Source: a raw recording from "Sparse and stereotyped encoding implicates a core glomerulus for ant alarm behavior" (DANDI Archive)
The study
The authors image odour-evoked calcium signals in the antennal lobe, the first smell centre of the brain, in living clonal raider ants (Ooceraea biroi). They ask how alarm pheromones are represented across glomeruli and how alike this is between individuals.

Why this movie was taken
It is one of many recordings, from the unilateral alarm pheromone set; other recordings use other pheromones, general odorants or paraffin oil control. It was not chosen for what it shows. A worker 97-104 days into adulthood (ObirOrco-QF2, 15xQUAS-GCaMP6s, ie1-DsRed) received 48% 4-methyl-3-heptanone from 2.3 to 7.3 s. GCaMP6s in olfactory sensory neuron axons brightens as calcium rises. Two-photon imaging of the right lobe; up is lateral, right anterior, though the picture may be rotated or mirrored. Left: fluorescence, dim planes brightened. Right: largest dF/F among planes against the first two volumes, black 0% or less to white +176%; falls are hidden, and movement or depth drift can cause speckle, patches or bright edges. Each frame is a maximum projection of 8 of 33 planes (35-140 µm deep, 15 µm apart), so depths overlap. Sideways shifts were corrected, bleaching was not. 40 volumes, about 1.2 s apart, 0-47.18 s; 0.385 µm per pixel.

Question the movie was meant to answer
Does fluorescence in the antennal lobe change around the odour pulse, and if so where, when and for how long?

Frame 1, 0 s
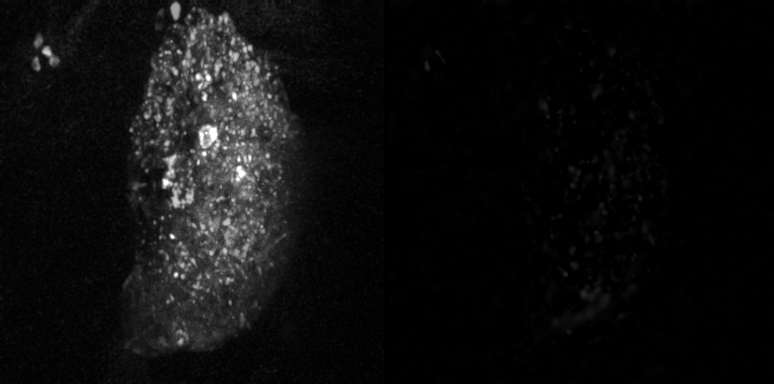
The antennal lobe is at rest, about two seconds before the alarm pheromone arrives. In ants, olfactory sensory neurons in the antenna each typically express one main odorant receptor with the co-receptor Orco, and neurons sharing a receptor send their axons to the same glomerulus. There they synapse onto projection neurons, which carry the signal to higher brain centres, and local neurons. An odour that opens the receptors makes these axons fire, calcium enters their terminals, and GCaMP6s brightens. Clonal raider ants have about 500 glomeruli, so the test is whether 4-methyl-3-heptanone recruits few or many of them, and for how long.

Resting GCaMP6s fluorescence already outlines the elongated lobe, so the sensory axons fill it before stimulation. The fine bright grains are probably axon terminals or reporter aggregates; the few very bright bodies, including one ring-like structure, could reflect strong expression or high resting calcium. Their brightness alone does not indicate an odour response. The dF/F map is nearly empty, as expected because this volume is part of its own baseline. The faint flecks and the weak band at the end opposite the tapered tip therefore show only small differences between the first two volumes, from noise, slight movement or spontaneous activity.

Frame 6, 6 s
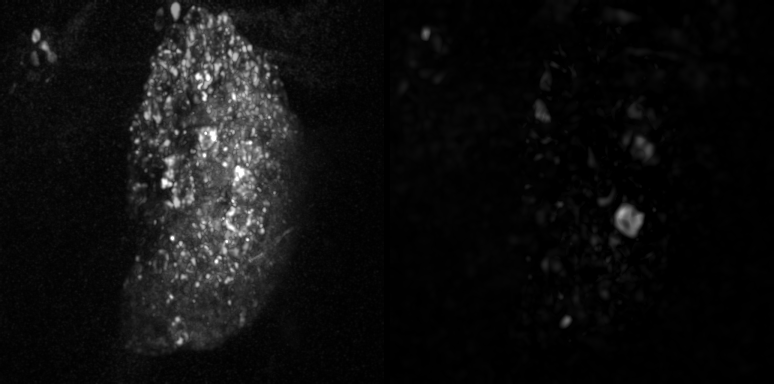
The alarm pheromone is now driving a sparse response that begins at slightly different times in different sensory axons. A compact patch on the edge opposite the lobe's convex side, toward the tapered tip, is clearest at 5 s (dF/F about 35%), and a fainter one appears beside it by 6 s. The same odour brightens this place at about 5 s in another recording of this lobe, and a similarly placed site in two other workers, so it is probably a responding glomerulus, although drift cannot be excluded.

The strongest response follows midway along the lobe, toward the convex edge. There, one glomerulus shows a faint crescent at 5 s and by 6 s loads to about 65% as a ring, also visible in raw GCaMP6s fluorescence. A ring would fit axon terminals concentrated at the glomerular rim. A weaker patch nearer the tapered tip doubles from 5 to 6 s, so another glomerulus may be joining. The lag of 2.5-3.5 s after nominal onset probably combines odour travel, calcium build-up and slow GCaMP6s.

Most of the lobe stays near baseline, and the thin arc already faint at 2 s is probably drift. The resting bright ring was steady to 2 s and has lost about 13% of its raw fluorescence by 6 s, through lower calcium or a depth shift.

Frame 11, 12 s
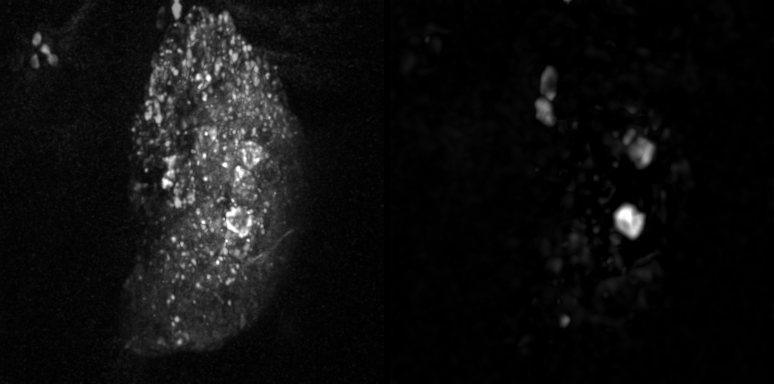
The alarm pheromone response outlasts its pulse. Axons in the main glomerulus keep gaining calcium after nominal offset at 7.3 s, reach about 145% dF/F by 10-11 s and then hold a plateau, with at most a slight easing by 12 s. In raw fluorescence its bright rim now surrounds a darker core, supporting terminals packed at the rim. GCaMP6s decays slowly, but a plateau nearly five seconds after offset suggests continued calcium entry, probably from lingering odour or sustained receptor-neuron firing.

The site nearer the tapered tip now looks like a genuine second glomerulus, since a weaker ring has emerged there in the raw signal. A small neighbour joins at 7-8 s, peaks at about 8 s and stays active.

The two patches on the opposite edge strengthen, the lower to about 70% by 12 s, with a matching rise in raw fluorescence. They take the same paired form in another recording of this lobe with the same odour, while most surrounding grains still keep their pattern here, so a true response of one or two further glomeruli is likelier than drift.

The ring that was bright at rest has lost about a third of its raw fluorescence, far more than its surroundings. Its axons have probably lost calcium, by a spontaneous fall or suppression, although a local depth shift could contribute.

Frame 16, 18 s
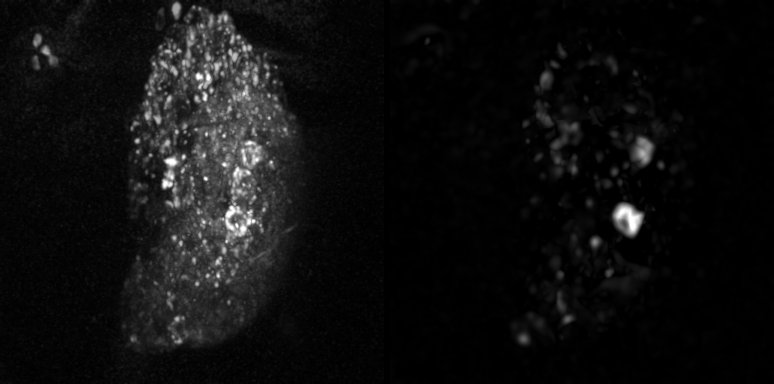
The main glomerulus stays loaded with calcium almost 11 s after the nominal end of the pulse: its mean dF/F is essentially level, about 130-140%, from 12 to 18 s. GCaMP6s releases calcium within about a second at room temperature (PMC5138832), so indicator lag alone cannot explain this. Its sensory axons probably keep firing, perhaps because odour lingers around the antenna, or clear calcium slowly. The second glomerulus also holds, with little net change, while its small neighbour falls to about half.

The lower patch on the opposite edge falls from about 70% at 12 s to below 20% by 16 s, while its partner declines more slowly. Because this loss comes before any large rise in speckle, it fits a real, briefer response there: receptor neurons at that site probably fall silent sooner than those of the main glomerulus. The irregular patch that appears beside them from about 14-15 s is different. It comes with small flecks across the lobe, as expected if the brain drifts slightly in depth, and is not convincing recruitment.

Drift may also contribute to the main signal, whose raw ring has become smaller and darker-cored, so its exact amplitude is uncertain.

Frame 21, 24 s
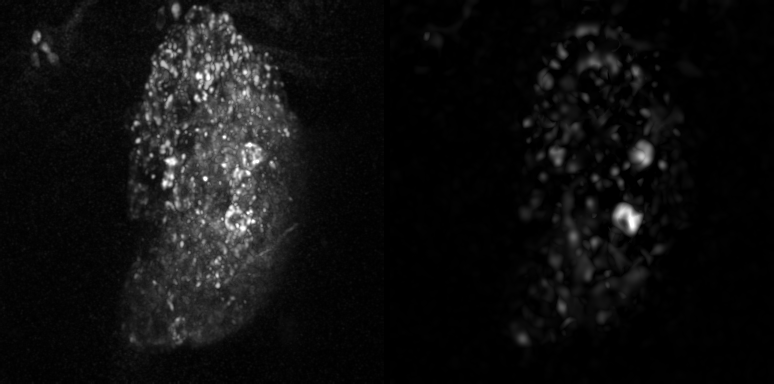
The sensory axons of the main glomerulus have begun a slow loss of calcium but are still heavily loaded about 17 s after the nominal end of the pulse: their dF/F falls by about 15% between 18 and 24 s, and the terminal-rich rim remains distinct in raw fluorescence. The second glomerulus does not follow; it creeps up to about 90%, its highest level so far. Both therefore keep a long tail, best explained by lingering odour or continued receptor-neuron firing. Slow calcium clearance could contribute, but the movie cannot separate these. The small neighbour persists weakly to 22 s and is lost at 23 s.

The new feature is not recruitment of more glomeruli. Between 22 and 23 s, small flecks and short arcs appear almost at once throughout the lobe, including its tapered margin, while the raw signal shows no matching set of newly bright glomeruli. A small shift of the brain, perhaps in depth, explains this better than receptor activation, and may also have hidden the neighbour. The edge site that responded early is now near baseline in its lower part, and what remains above it can no longer be told from this speckle. Convincing late activity is limited to the main and second glomeruli.

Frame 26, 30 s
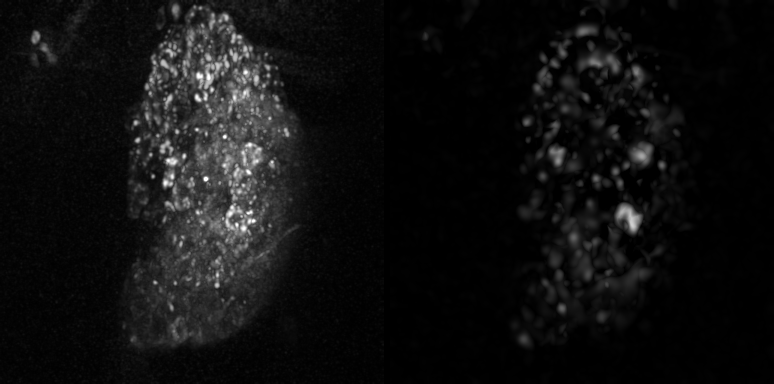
Calcium keeps falling slowly in the responding sensory axons, more than 20 s after the nominal end of the pulse. The main glomerulus loses about a quarter of its dF/F between 24 and 30 s; the second holds until about 25-27 s, then weakens through 30 s. The rest of the lobe keeps nearly constant raw fluorescence, so general bleaching explains little of the loss. Receptor-neuron firing is probably waning as odour clears, although a residual shift could contribute, since both rims are also less distinct in raw fluorescence.

The brain's movement provides a useful test at 27 s. Flecks across the lobe and the patches on the opposite edge fade together and then return at 28 s, as the tissue moves back toward its earlier section and out again, while both glomeruli remain bright. Compared with 21 s, when the section was similar, the main glomerulus is about 20% lower and the second unchanged. This strengthens the case for real calcium signals at those two sites, for a faster decay at the main one, and for the early response at the opposite edge having ended, leaving only displacement there. No new glomerulus convincingly joins, so the response remains sparse but exceptionally long.

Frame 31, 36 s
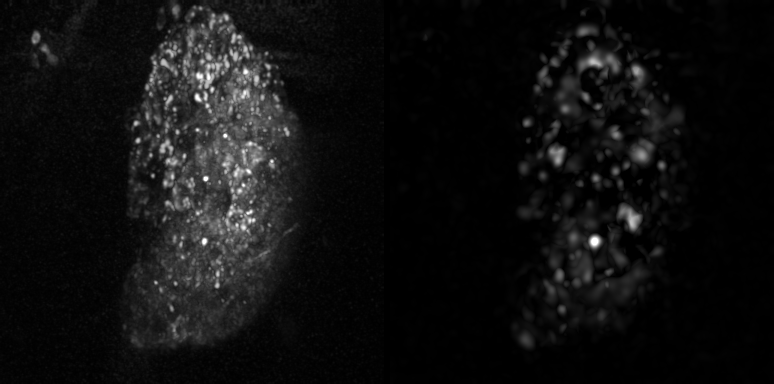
The alarm pheromone response keeps waning slowly in the main glomerulus. Its sensory axons hold most of their 30 s calcium until about 33 s, then dim through 36 s, and the terminal-rich rim becomes harder to pick out in raw fluorescence. Speckle and background fluorescence barely change, so falling axonal calcium remains the likelier cause and bleaching can add little. The second glomerulus brightens briefly at 34 s but is back near or slightly below its 30 s level by 36 s, so there is no convincing second activation.

The new event is a compact body beside the main glomerulus, toward the broad end. It grows from about 31 s and outshines both glomeruli in dF/F by 35-36 s, with a matching bright point in raw fluorescence. It is far smaller than a glomerulus and has no rim, so recruitment by the odour is unlikely. It already flickered at 17-18 s and again at 23 s, just as widespread speckle appeared, and a bright point turns up late at the same place in another recording of this lobe with a different alarm pheromone. A bright body drifting into an imaged plane is therefore the best explanation; a calcium-loaded axonal swelling is less likely.

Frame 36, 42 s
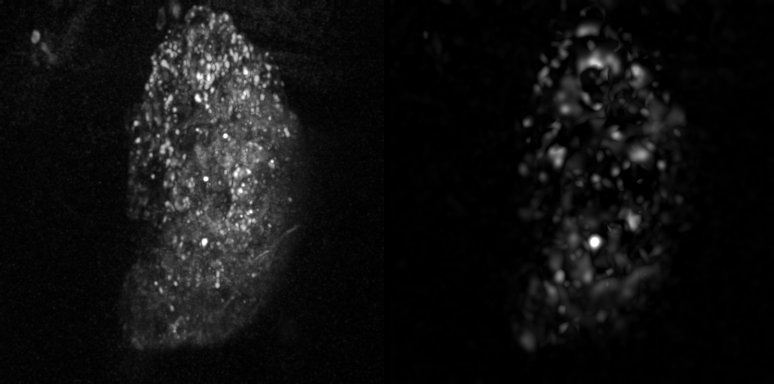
The alarm pheromone response is ending at different rates in the two glomeruli. Calcium in the sensory axons of the main glomerulus keeps falling steadily, to about 40% dF/F by 42 s, roughly a quarter of its peak, leaving a small, dim remnant some 35 s after the nominal end of the pulse. The second glomerulus stays near its 36 s level, with a slight rise around 38-40 s that is gone by 42 s, and its residual dF/F now exceeds that of the main site.

The surrounding speckle changes only modestly, and a uniform bleach or whole-lobe shift would not easily dim one site and spare the other. Receptor neurons at the main site are probably falling silent as odour clears. The second site may have a slower-closing or more sensitive receptor, but its smooth, rimless patch could also be partly residual displacement.

The compact body stays at maximum dF/F from 36 to 42 s. That makes a brief spontaneous calcium spike unlikely and favours a bright body shifted into an imaged plane. No new glomerulus convincingly joins.

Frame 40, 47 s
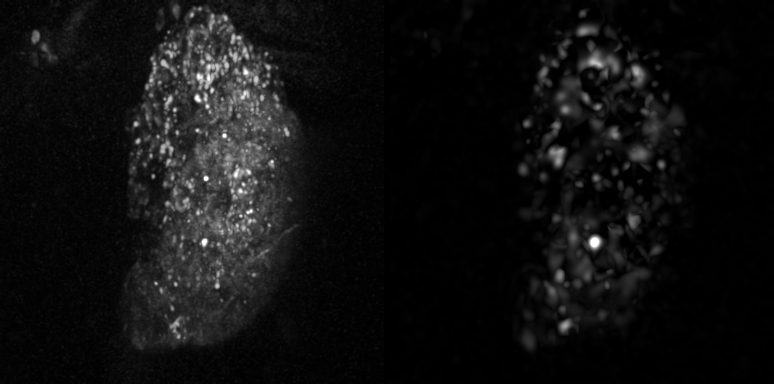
The second glomerulus is now losing its calcium too, so the alarm pheromone response is nearly over at both late sites. Its sensory axons hold through 44-45 s, then dim clearly at 46 and 47 s, while the patch on the opposite edge and most speckle barely change. That selective fall makes a fixed displacement artefact less likely than I suggested at 42 s, and fits receptor neurons quieting as odour clears. A small local shift remains possible over just two volumes. The main glomerulus fades further to a faint remnant, so neither site has fully returned to baseline when recording ends, about 40 s after the nominal offset.

The compact body stays at maximum dF/F, still unlike a brief calcium spike. A few grains near the broad end brighten slightly, too little to count as recruitment. Overall, the pheromone convincingly recruits two long-lasting glomeruli in this lobe, probably with a briefer site on the opposite edge that led them and a small transient neighbour. That sparseness agrees with other work on this ant, in which only a few of about 500 glomeruli answer this compound (PMC11265976). Local movement may hide weaker responses.

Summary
In the ant antennal lobe, sensory axons from neurons thought to share one odorant receptor converge on one glomerulus, so an odour is represented by which glomeruli load with calcium. At rest (0 s), the axons already show dense granular GCaMP6s fluorescence. The alarm pheromone arrived nominally at 2.3 s. At about 5 s a patch on the edge opposite the convex side brightened first; by 6 s axons of one glomerulus, midway along the lobe toward its convex edge, loaded strongly as a ring. A second glomerulus nearer the tapered tip strengthened from 5-6 s and was clear by 12 s; a small neighbour joined at 7-8 s, halved by 18 s and was lost by 23 s. The lower edge patch peaked at 11-12 s and fell sharply by 16 s. The main glomerulus rose until 10-11 s, past the 7.3 s offset, held to about 18 s, then declined steadily, reaching half its peak near 34 s. The second peaked later, around 22-25 s, held a lower level until 44-45 s, then dimmed. Lingering odour or continued firing probably sustained both. Widespread speckle from 22-23 s mostly reflects movement.

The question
Yes, fluorescence changes around the pulse, but the movie answers only partly. Where and when it begins are clear: two glomeruli brighten from about 5-6 s, within the pulse, and the 12 s frame shows both in the map and in raw fluorescence. The edge site is a probable third responder, brief and slightly earlier: the same odour lights it in another recording of this lobe, and a similarly placed site in two other workers. The small neighbour is a weaker, transient candidate. How long is less certain. Both main sites remain bright at 24 s, the main one is clearly fading by 36 s, and only faint remnants persist at 47 s, so recovery is incomplete. Movement blurs late amplitudes and could hide weak responses; background fluorescence changes little after 12 s, so bleaching matters less. The irregular late edge patch, late speckle and compact body are not convincing odour responses. The main and second sites respond in the same way in a repeat trial, but without the paraffin oil control pheromone specificity is not established; another alarm compound also lights the main site.

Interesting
The two glomeruli decay differently: between 21 and 27 s, when the imaged section was similar, the main site fell about 20% while the second did not change, and the second held until 44-45 s. Their receptors may differ in sensitivity or closing rate. I am moderately confident of the difference, less of its cause. Varying dose and pulse length while measuring odour at the antenna would test it.

A ring-like body, very bright at 0 s, was steady to 2 s, lost about a third of its raw fluorescence by 12 s and was not distinct at 24 s. Other recordings of this lobe lack the bright ring although the grains around its place match, so it is probably a glomerulus with high calcium that fell quiet, spontaneously or through suppression by odour; a local depth shift remains possible. My confidence is moderate that calcium fell and low that odour caused it. A longer baseline, signed dF/F, a calcium-insensitive reference and paraffin oil trials would decide.

Responding axons form bright rims around darker cores at 12 s, suggesting that terminals concentrate at the glomerular edge. I am fairly confident of the pattern at the main site; projection overlap could alter it. Staining axons, projection neurons and synapses in the same glomerulus would show whether inputs are layered.

